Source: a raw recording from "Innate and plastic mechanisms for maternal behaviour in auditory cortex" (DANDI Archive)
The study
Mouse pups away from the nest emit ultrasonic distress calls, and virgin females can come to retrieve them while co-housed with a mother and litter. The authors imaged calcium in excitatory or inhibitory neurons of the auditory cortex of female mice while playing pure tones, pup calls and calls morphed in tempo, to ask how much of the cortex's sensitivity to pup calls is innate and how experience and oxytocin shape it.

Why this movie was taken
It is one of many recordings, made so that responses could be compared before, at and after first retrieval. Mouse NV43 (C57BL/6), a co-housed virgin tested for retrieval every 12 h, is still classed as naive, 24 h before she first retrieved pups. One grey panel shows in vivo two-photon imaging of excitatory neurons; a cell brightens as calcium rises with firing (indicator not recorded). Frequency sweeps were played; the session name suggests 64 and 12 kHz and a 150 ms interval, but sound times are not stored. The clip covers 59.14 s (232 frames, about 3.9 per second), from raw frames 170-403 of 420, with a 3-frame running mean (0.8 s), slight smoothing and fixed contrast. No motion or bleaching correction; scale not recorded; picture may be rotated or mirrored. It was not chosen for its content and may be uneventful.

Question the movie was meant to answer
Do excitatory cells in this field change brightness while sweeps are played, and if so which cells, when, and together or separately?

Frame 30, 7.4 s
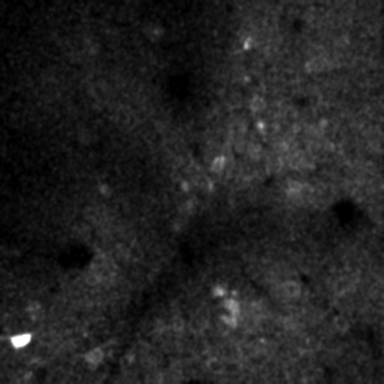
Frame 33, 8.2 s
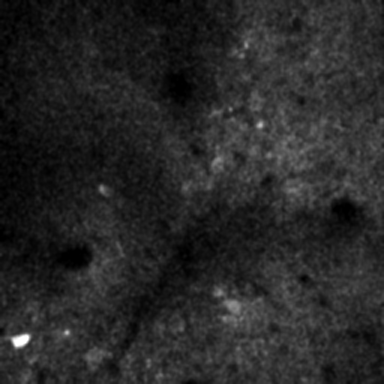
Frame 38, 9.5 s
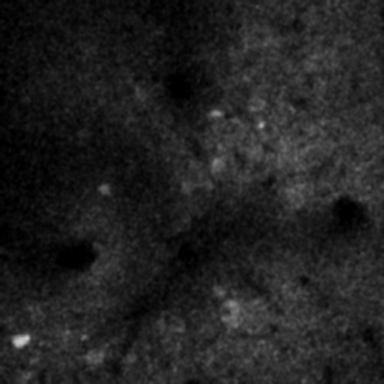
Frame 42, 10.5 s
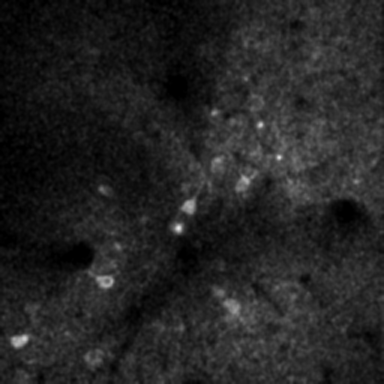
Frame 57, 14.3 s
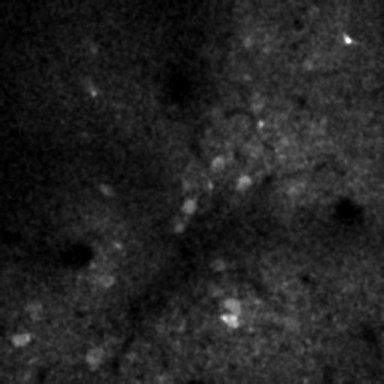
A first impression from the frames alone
The band-side trio cell bursts once every second neuropil cycle, about 20 s apart. The frames show this cell very bright near 1.5 s, 21.2-21.8 s and 42.0-42.2 s, and dim at the equivalent phase of the intervening cycles (11.8, 32.0, 52.2 s). The spacing is close to two 10.2 s neuropil periods, and each burst falls about 3 s after an observed or extrapolated neuropil peak. The notes tested only a 10.2 s repeat, so this pattern would have been missed. Inference: if two sweep types alternate, the cell could prefer one and fire late or as a rebound. Three bursts could also match by chance, a smaller flare near 35.1 s does not fit, and 3 s is long for an auditory response.

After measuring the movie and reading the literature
Three 20-second bursts of one cell; alternation unproven
One mouse auditory cortex cell flared strongly three times about 20 seconds apart, on every second cycle of the background signal, but with only three flares, a borderline statistical test and no record of the sound times, it cannot be said whether this is a response to sound or coincidence.

Two tests this claim needs could not be run: aligning bursts with sweep identity, and looking for bursts outside the clip. Any link to sound is therefore untested.

What is seen: in 1 of 40 segmented cells, 3 large calcium bursts rise at frames 6, 81 and 162, about 19 and 21 s apart. The neuropil brightens every 40 frames, probably once per sweep trial (inferred from file lengths). After successive cycle starts the cell reads high, low, high, low, high, low, with the first cycle partly extrapolated. The bursts belong to the cell: tissue beside it hardly changes, shift is under a pixel and the touching cells behave differently. Averaging over three frames cannot create a 20 s spacing; showing only 6 of an inferred 10 cycles could flatter it.

Is alternation more than coincidence? The evidence is mixed. On one side, this cell has the highest alternation score of 400 cell-by-split combinations, and shuffles corrected for choosing among 40 cells give 0.06 and 0.03 for two scores. Its lag score is also the highest of 166 cells in five movies. On the other side, there are only three bursts; if the search had been open to any lag the corrected value is 0.37; arbitrary splits of the cycles are obeyed by more cells (9-16) than alternation is (6); another cell splits them arbitrarily at 3.27 SD against 3.29; and at least five smaller peaks are off pattern.

The same cell in the pup-call recording is ambiguous. Three of its 7 peaks are 81 and 80 frames apart and fall 7-8 frames into inferred trials, but the other 4 do not fit, including the most prominent, and the phase is not that of the sweep movie. My earlier statement that it is merely irregular there was too strong.

The proposed cause, preference for one of two alternating sweeps, lacks support: the session name gives one frequency pair, neuropil amplitude falls steadily rather than alternating, and the peaks come 2.6-3.6 s after the neuropil peak. But it is not excluded.

I favour coincidental timing of a very active cell, at about 55%, ahead of an unreliable late sweep response (20%), alternating stimuli (12%) and a 20 s rhythm or two-cycle memory (12%). Sweep selectivity of cortical pyramidal cells is known (PMC7804939); only the spacing in one cell would be new. The source paper was not readable. Raw frames 1-169 and the stimulus log would decide it; the claim covers this one cell only.

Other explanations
A. One repeated sweep, late and unreliable response that happened to succeed on cycles 1, 3, 5; about 20%. For: the rises share phase 1-6 of the 40-frame cycle; 18 of 75 onsets in other cells fall at phase 0-3 (7.5 expected), though 8 lie in frames 40-47 alone. Against: 3 events, 2.6-3.6 s delay.
B. Two alternating sweep types, one preferred; about 12%. For: six-cycle alternation, known direction selectivity, A's rank and corrected P of 0.03-0.06. Against: one frequency pair and one interval in the session name, no alternation in neuropil, no excess of cells sharing the split. A stimulus log is needed.
C. Intrinsic or state rhythm near 20 s, or two-cycle memory; about 12%. For: 80-81 frame spacing of 3 of 7 peaks in the calls movie. Against: the other 4, and lag-80 correlation 0.12 there.
D. Imaging artefact; about 1%. Against: shift below 1 px, steady tissue beside the cell, neighbours differ (A-B 0.25, A-C 0.02).

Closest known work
Nearest: PMC7804939 (passages opened): two-photon imaging of L2/3 pyramidal cells in awake mouse A1 with FM sweeps; 429 of 1292 cells respond, 68% of those direction-selective. Same: sweeps, excitatory cells, imaging. Differs: known stimulus times, five-trial averages, no every-second-presentation bursting in the passages read. Left as new: only the alternate-cycle spacing of one cell, which is unproven.
PMC2214813 (passages opened): sparse responses in awake rat auditory cortex, half of cells unresponsive, mixed with responsive ones. Differs: spikes, 50 ms windows.
PMC11538960 (passages opened): up and down ultrasonic sweeps, random order, two-photon, developing mice, single-trial traces. Differs: age, random order.
PMC8057817 (passages opened): OFF responses and trial variability in awake mouse auditory cortex. Differs: tied to known sound offset.
PMC8387235 (passages opened): co-housed virgins, tetrodes and photometry; no sweep imaging in passages read.
PMC6458908 (abstract only): spiking on tens of seconds in prefrontal cortex.

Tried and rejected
Withdrawn from my first draft: that the cell is simply irregular in the calls movie (3 of its 7 peaks are 80-81 frames apart); that the pattern is an artefact or clearly chance; and the Bonferroni value 0.08, now replaced by max-statistic shuffles (0.06 lag score, 0.03 gap, 0.365 over any lag).
Rejected as cause: motion, saturation, bleed-through; alternating neuropil amplitude, and alternation across the population. Cell (44,247), second in lag-80 score, is mainly two broad events near frames 24 and 110. In a scan of cycle lengths 32-48, another cell (184,211) scores 3.38 at 42 frames against 3.29 for A at 40. A tones cell in another mouse (351,327) peaks near frames 55, 135, 214. The first calls-movie trio plot used unshifted positions; corrected in checks.
Not possible: alignment to sweep identity, bursts outside the clip. Not run: circular shifts as such; they would keep the 80-frame spacing and test phase only.
Shuffles assume an approximate 12-frame decay and 11-frame blocks. The 3-frame mean and smoothing can blur onsets by about a frame but cannot make 80-frame spacing; display scaling and clipping do not create it. Excerpting can: 6 of an inferred 10 cycles are seen and burst 1 sits on the clip edge, so a short window may look more regular than the whole.

